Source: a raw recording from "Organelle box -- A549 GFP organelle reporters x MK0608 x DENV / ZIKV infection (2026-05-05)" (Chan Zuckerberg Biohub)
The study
Live human A549 lung adenocarcinoma cells carry one GFP organelle marker and one mCherry virus reporter. Wells combine no infection or infection (dengue or Zika virus) with MK-0608, an inhibitor of viral genome replication, or its solvent DMSO. Imaging is by spinning-disk confocal every 6 h.

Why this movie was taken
It is one of 16 fields from well G2, uninfected with DMSO, the vehicle control for wells with MK-0608 or Zika virus. Fields may overlap and are not independent replicates; this one was not chosen for its content. Top left: GFP-G3BP1, a stress granule marker. Top right: label-free phase, one plane. Bottom left: mCherry pAL17, a Zika translocation sensor; from general knowledge, such sensors are anchored in the endoplasmic reticulum and move into the nucleus once cut by viral protease. Bottom right: merge, GFP green, mCherry magenta. Four frames, at 0, 6, 12 and 18 h after the first; 0.353 µm per pixel. GFP is a maximum projection that may miss part of the cell depth. Gamma is 0.7, contrast is fixed and bright parts can saturate. Bleaching, drift and focus are uncorrected. Cells can move, divide or detach unseen between frames.

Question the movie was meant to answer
Without virus or drug, how do the cells, the G3BP1 signal and the sensor signal look over 18 h, and does anything change?

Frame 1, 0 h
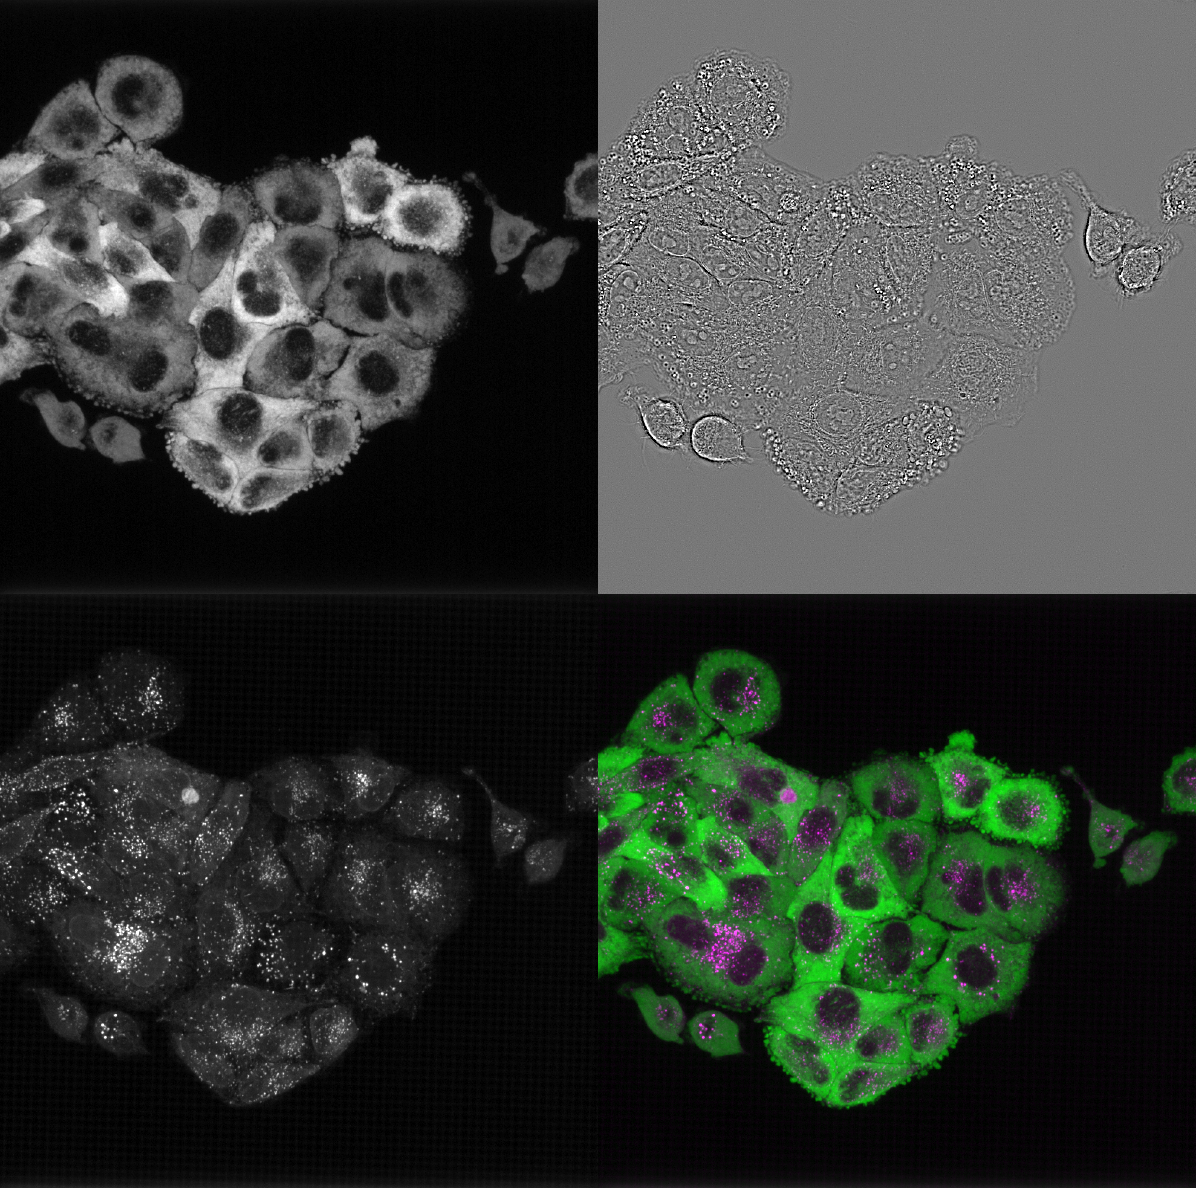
These A549 cells form an epithelial island, pressed together along their shared borders, with a few smaller, less spread cells lying apart. G3BP1 is an RNA-binding protein that normally stays dispersed in the cytosol. When stress stalls translation initiation, untranslated mRNA is released and G3BP1 condenses with it into stress granules. The pAL17 sensor should stay on the endoplasmic reticulum until Zika protease cuts it, freeing mCherry to enter the nucleus. With neither virus nor inhibitor, this well tests how steady both readouts are by themselves.

At the start the cells look unstressed by the G3BP1 criterion: it fills the cytoplasm smoothly, leaves nuclei dark and forms no obvious large, bright granules. Its level differs strongly between neighbours, probably through uneven reporter expression. Several cells appear to have two or lobed nuclei, and free margins carry small, G3BP1-containing knobs, perhaps blebs or ruffles.

The sensor gives no general nuclear accumulation, as expected without protease. Besides a faint cytoplasmic haze it collects in puncta, often beside the nucleus; these may be lysosomes, where mCherry resists degradation. One cell also holds a round sensor-filled body smaller than a typical nucleus, possibly a vacuole or engulfed debris, so one bright round object would not by itself demonstrate cleavage.

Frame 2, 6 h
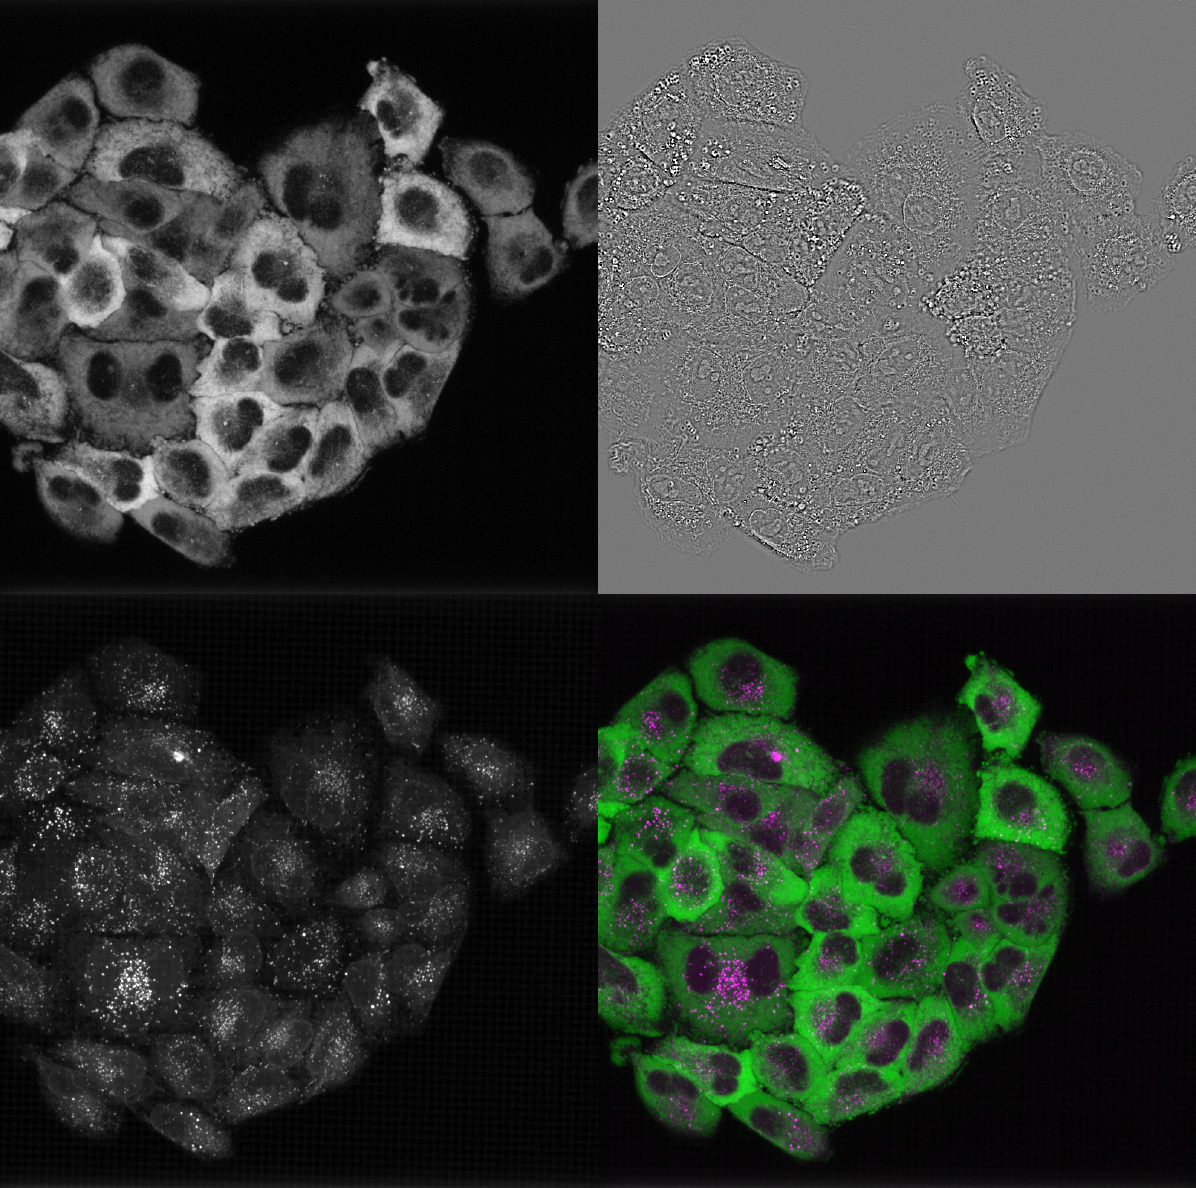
Without virus or drug, the epithelium is remodelling and dividing while both readouts hold. Two small, rounded, blebbing cells with dim G3BP1 now lie together inside the island, near its margin; they are probably newborn daughters re-spreading after a division in the gap, though no mitotic figure is visible. Beside them, two neighbouring cells with a border between them have lobed or fragmented nuclei. All four lie where two dim-G3BP1 cells, one with a micronucleus-like body, lay at 0 h, so both may have divided, at least one faultily; lineage is uncertain.

The small cells that lay apart have probably spread: flat cells of similar G3BP1 level occupy their places, the lower pair joined to the island. One bright-G3BP1 marginal cell has crawled outward by about 30 µm, and the margin carries fewer knobs. Cells cover about 57% of the field, up from 43%.

G3BP1 stays dispersed, with a few faint specks. Sensor puncta persist without nuclear filling, although the newborn pair carries more diffuse haze than most cells, probably because it is thicker. A large binucleate cell keeps a dense cluster between its nuclei. In a different, single-nucleus cell, probably the one that held it at 0 h, the round sensor body has condensed from about 5 to under 4 µm and grown brighter, consistent with a condensing vacuole or lysosome rather than cleavage.

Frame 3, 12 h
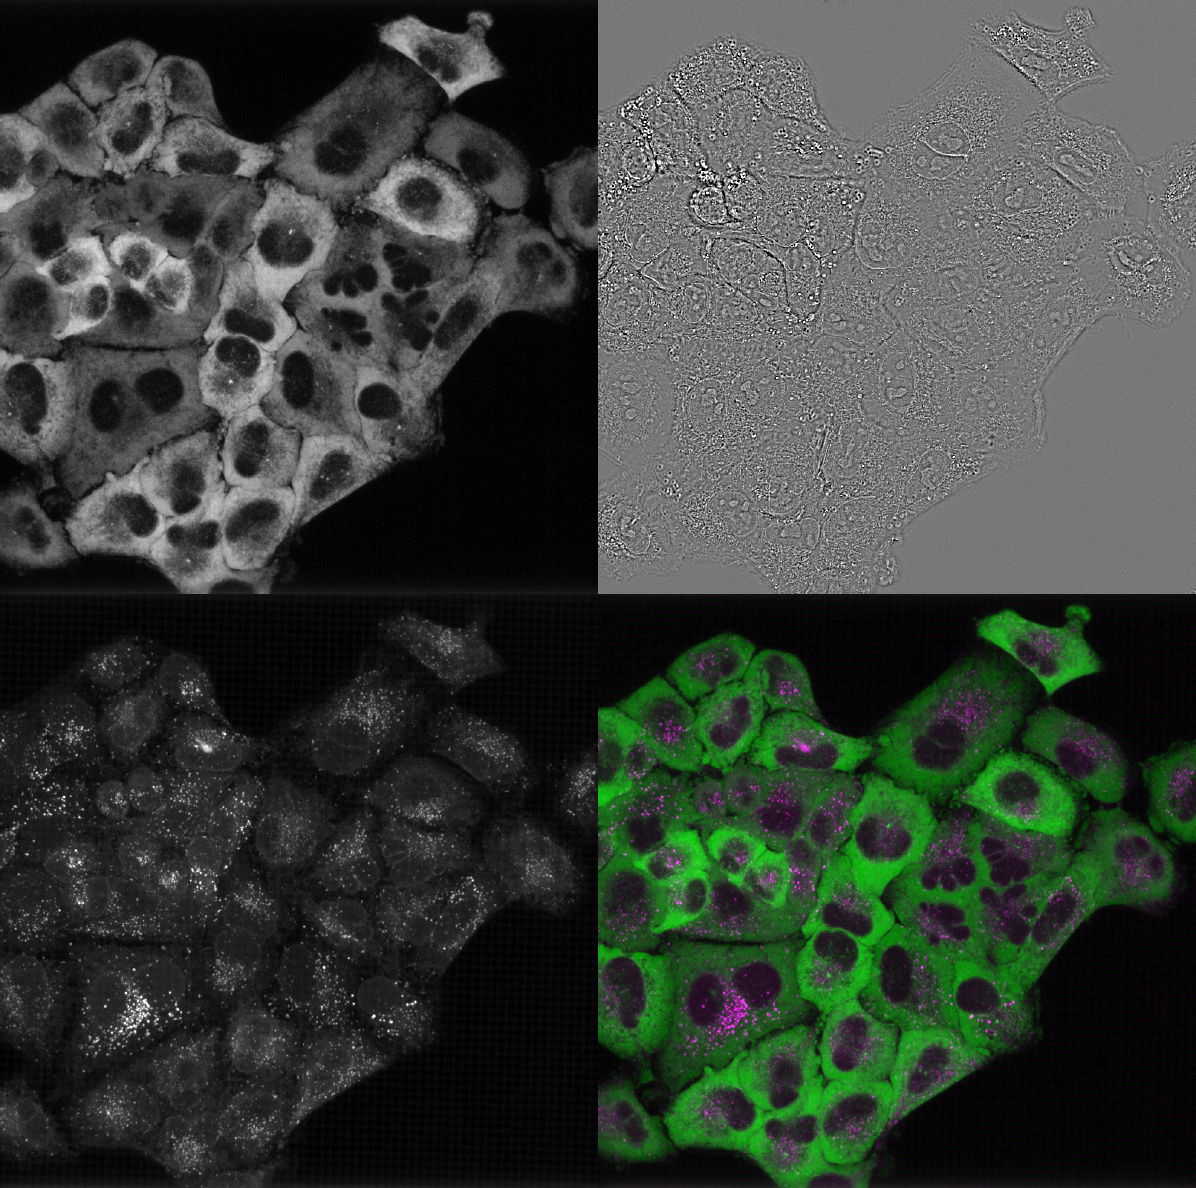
Proliferation continues, visible in its products: two strongly G3BP1-expressing neighbours inside the island have been replaced by four small cells of similar level, lying in two pairs. A cell at the upper margin has likewise given way to two, and a small, rounded, hazy pair has appeared among dim-G3BP1 cells, probably newborn daughters; no mitotic figure was caught.

Near the margin, four groups of nuclear lobes now lie in an area of similar G3BP1 level. This needs no new division: the two lobed cells and the rounded pair beside them at 6 h already make four, so the pair has probably spread and revealed lobed nuclei of its own. Lagging chromosomes enclosed in separate envelopes could produce such lobes; in other cells they form micronuclei (PMC6505630). Nuclear fragmentation in apoptosis fits less well, since the cytoplasm stays spread and attached.

The island is also spreading: the pair beyond its edge has moved into contact with it, and one free margin is smooth and straight, perhaps under actomyosin tension. The large binucleate cell persists undivided, keeping its dense sensor puncta.

G3BP1 remains dispersed, with sparse specks, and the sensor shows no general nuclear filling. Its bright puncta are sparser per cell area than at 6 h (about 12 against 19 per 1,000 µm²), probably shared out as cells grow and divide. Division and migration alone therefore trigger neither readout here.

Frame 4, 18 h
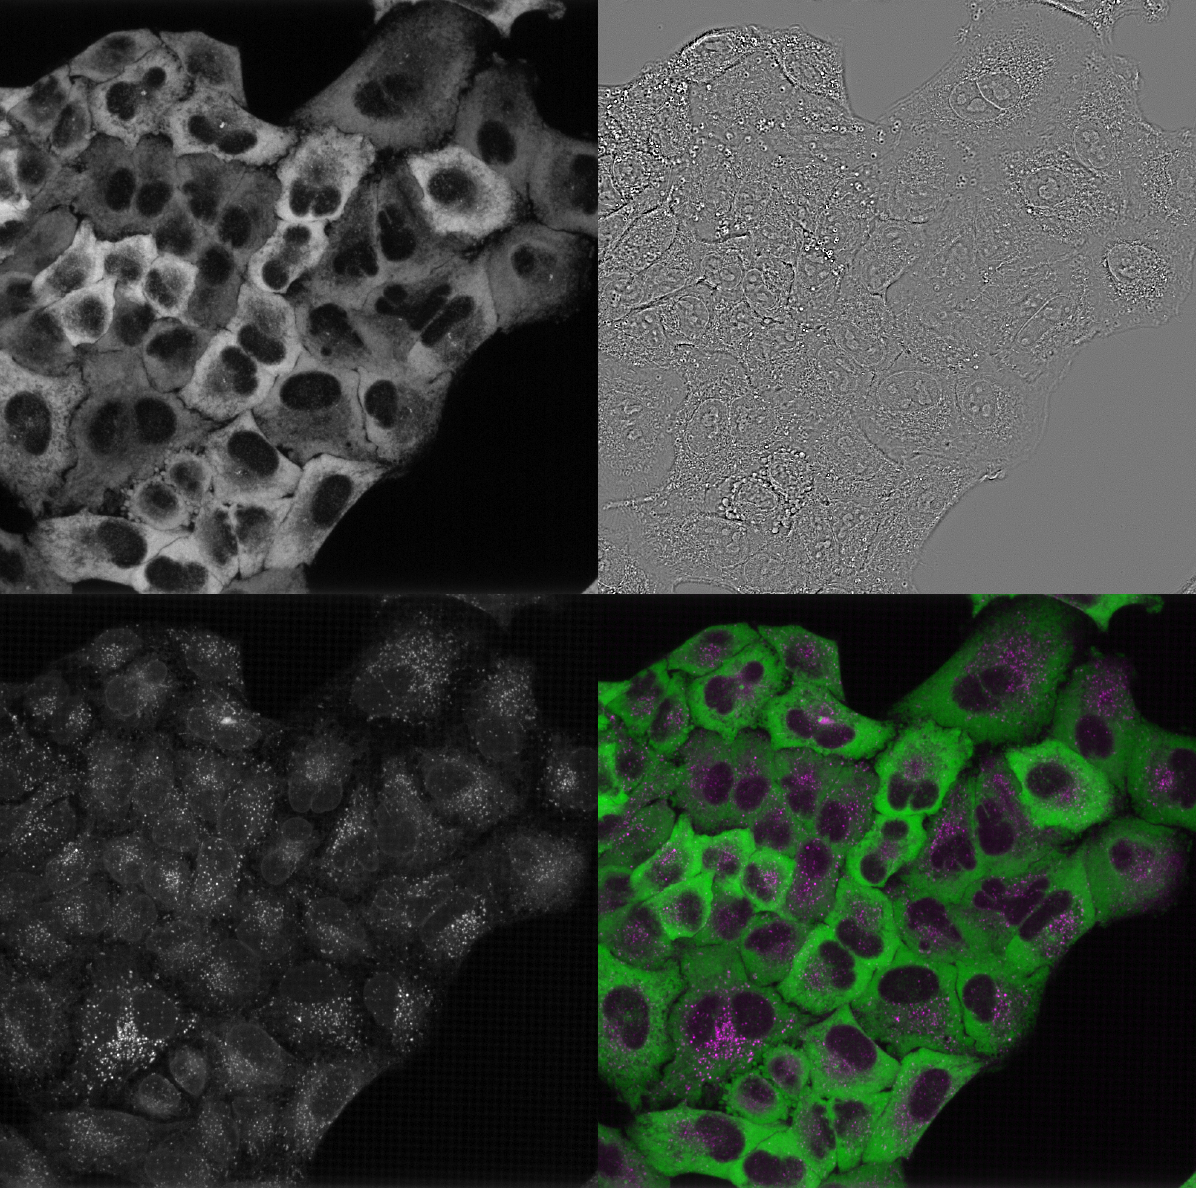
Growth continues without virus or drug. Two rounded, blebbing cells near the lower margin are probably daughters starting to re-spread after division, when blebs are common as the cortex relaxes. Early apoptosis is possible, but the nuclei look intact. A strongly G3BP1-expressing cell has also given way to two, one with a two-lobed nucleus and one apparently with two nuclei. The small rounded pair seen at 12 h among dim-G3BP1 cells has been replaced by flat cells with dark nuclei, so those were probably newborn too; a larger neighbour there may also have divided. A formerly separate cell now touches the island.

The four lobed nuclear groups have changed: lobes are fewer and broader, and borders separate at least some groups, so they belong to individual cells. One small micronucleus-like body remains. The large binucleate cell still does not divide.

G3BP1 stays dispersed with sparse specks. The sensor remains punctate, but the rounded pair carries a diffuse haze around and over its nuclei, probably because rounded cells are thicker. Bright puncta have thinned again, to about 7 per 1,000 µm² of cell, although summed punctate signal in the field falls by less than a tenth. The baseline of dispersed G3BP1 and no nuclear filling therefore holds over 18 h, but recent division could mimic weak translocation.

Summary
These uninfected A549 cells behaved as a growing epithelium, dividing, re-spreading and rearranging their contacts; cell cover rose from about 43% to 75% of the field. G3BP1 condenses when stress blocks translation initiation and releases mRNA; here it stayed dispersed from 0 to 18 h, with sparse specks that did not clearly increase. Without Zika protease the sensor should remain uncut; it stayed mainly in cytoplasmic puncta, probably partly lysosomal, where mCherry resists proteases (PMC10085801). These puncta did change: bright ones fell about fourfold per cell area, from 25 to 7 per 1,000 µm². Between 0 and 6 h, separate small cells probably spread, margins lost many knobs, and a rounded newborn pair lay beside two lobed cells. By 12 h four lobed nuclear groups lay there, two of them probably from that pair; two bright-G3BP1 cells had given way to four, and another rounded pair had appeared. By 18 h that pair had flattened, one more bright cell had become two, and a third rounded pair was present. No mitotic figure was caught.

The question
The cells change, by growth, spreading and probable division, but neither readout shows its response. No frame shows a stress granule response or general nuclear filling. The same measurements detect both in a Zika-infected field of this dataset: there the sensor's nuclear-to-cytoplasmic ratio rises from about 1 to 3 and strong G3BP1 specks from about 80 to over 500, whereas here the ratio stays at 1.1 to 1.2 and specks at 20 to 45. The sensor is not constant, however: its puncta dim, as they also do in another field of this well and in one uninfected MK-0608 field, while the diffuse signal stays nearly level. Summed punctate signal falls only about 5% in this field and about 10% in the undivided binucleate cell, so a stable pool shared among more, wider cells explains the thinning better than bleaching alone; movement across the field edge limits this. Median G3BP1 signal also falls by about a third here but hardly in the other field, so it is not a shared change; spreading or a changed mix of cells may explain it. Brief granules could fall between frames. Sensor outlines at some nuclei, present from 0 h, may be nuclear envelope, and minor leakage is not excluded. Rounded pairs at 6, 12 and 18 h show how division could mimic weak translocation. The few fields compared are not independent replicates.

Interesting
First, the lobed nuclei (6–18 h) suggest that chromosome missegregation or a distorted envelope is compatible with continued spreading and perhaps division. I am moderately sure the nuclei are abnormal, less sure of lineage: the four cells at 6 h may descend from two at 0 h, one already with a micronucleus-like body. Imaging every few minutes with a histone marker, plus lamin staining, would test this.

Second, the large binucleate cell never visibly divided over 18 h and kept dense sensor puncta between or beside its nuclei, which drew closer, from about 23 to 16 µm apart. It may be arrested after failed cytokinesis, with lysosomes gathered near its centrosomes. Its persistence is clear; arrest is a guess, since 18 h may be less than one cycle. Longer tracking, EdU, p21, LAMP1 and centrosome staining would help.

Third, a round sensor body about 5 µm across at 0 h, from which G3BP1 was excluded, appears to condense by 6 h into a compact, bright body that remains beside a nucleus through 18 h, elongated from 12 h. It may be a condensing lysosome or engulfed debris, or an aggregate. Identity across frames is likely but not certain. LAMP1 and ER markers, an acidity dye and frequent imaging could distinguish these.

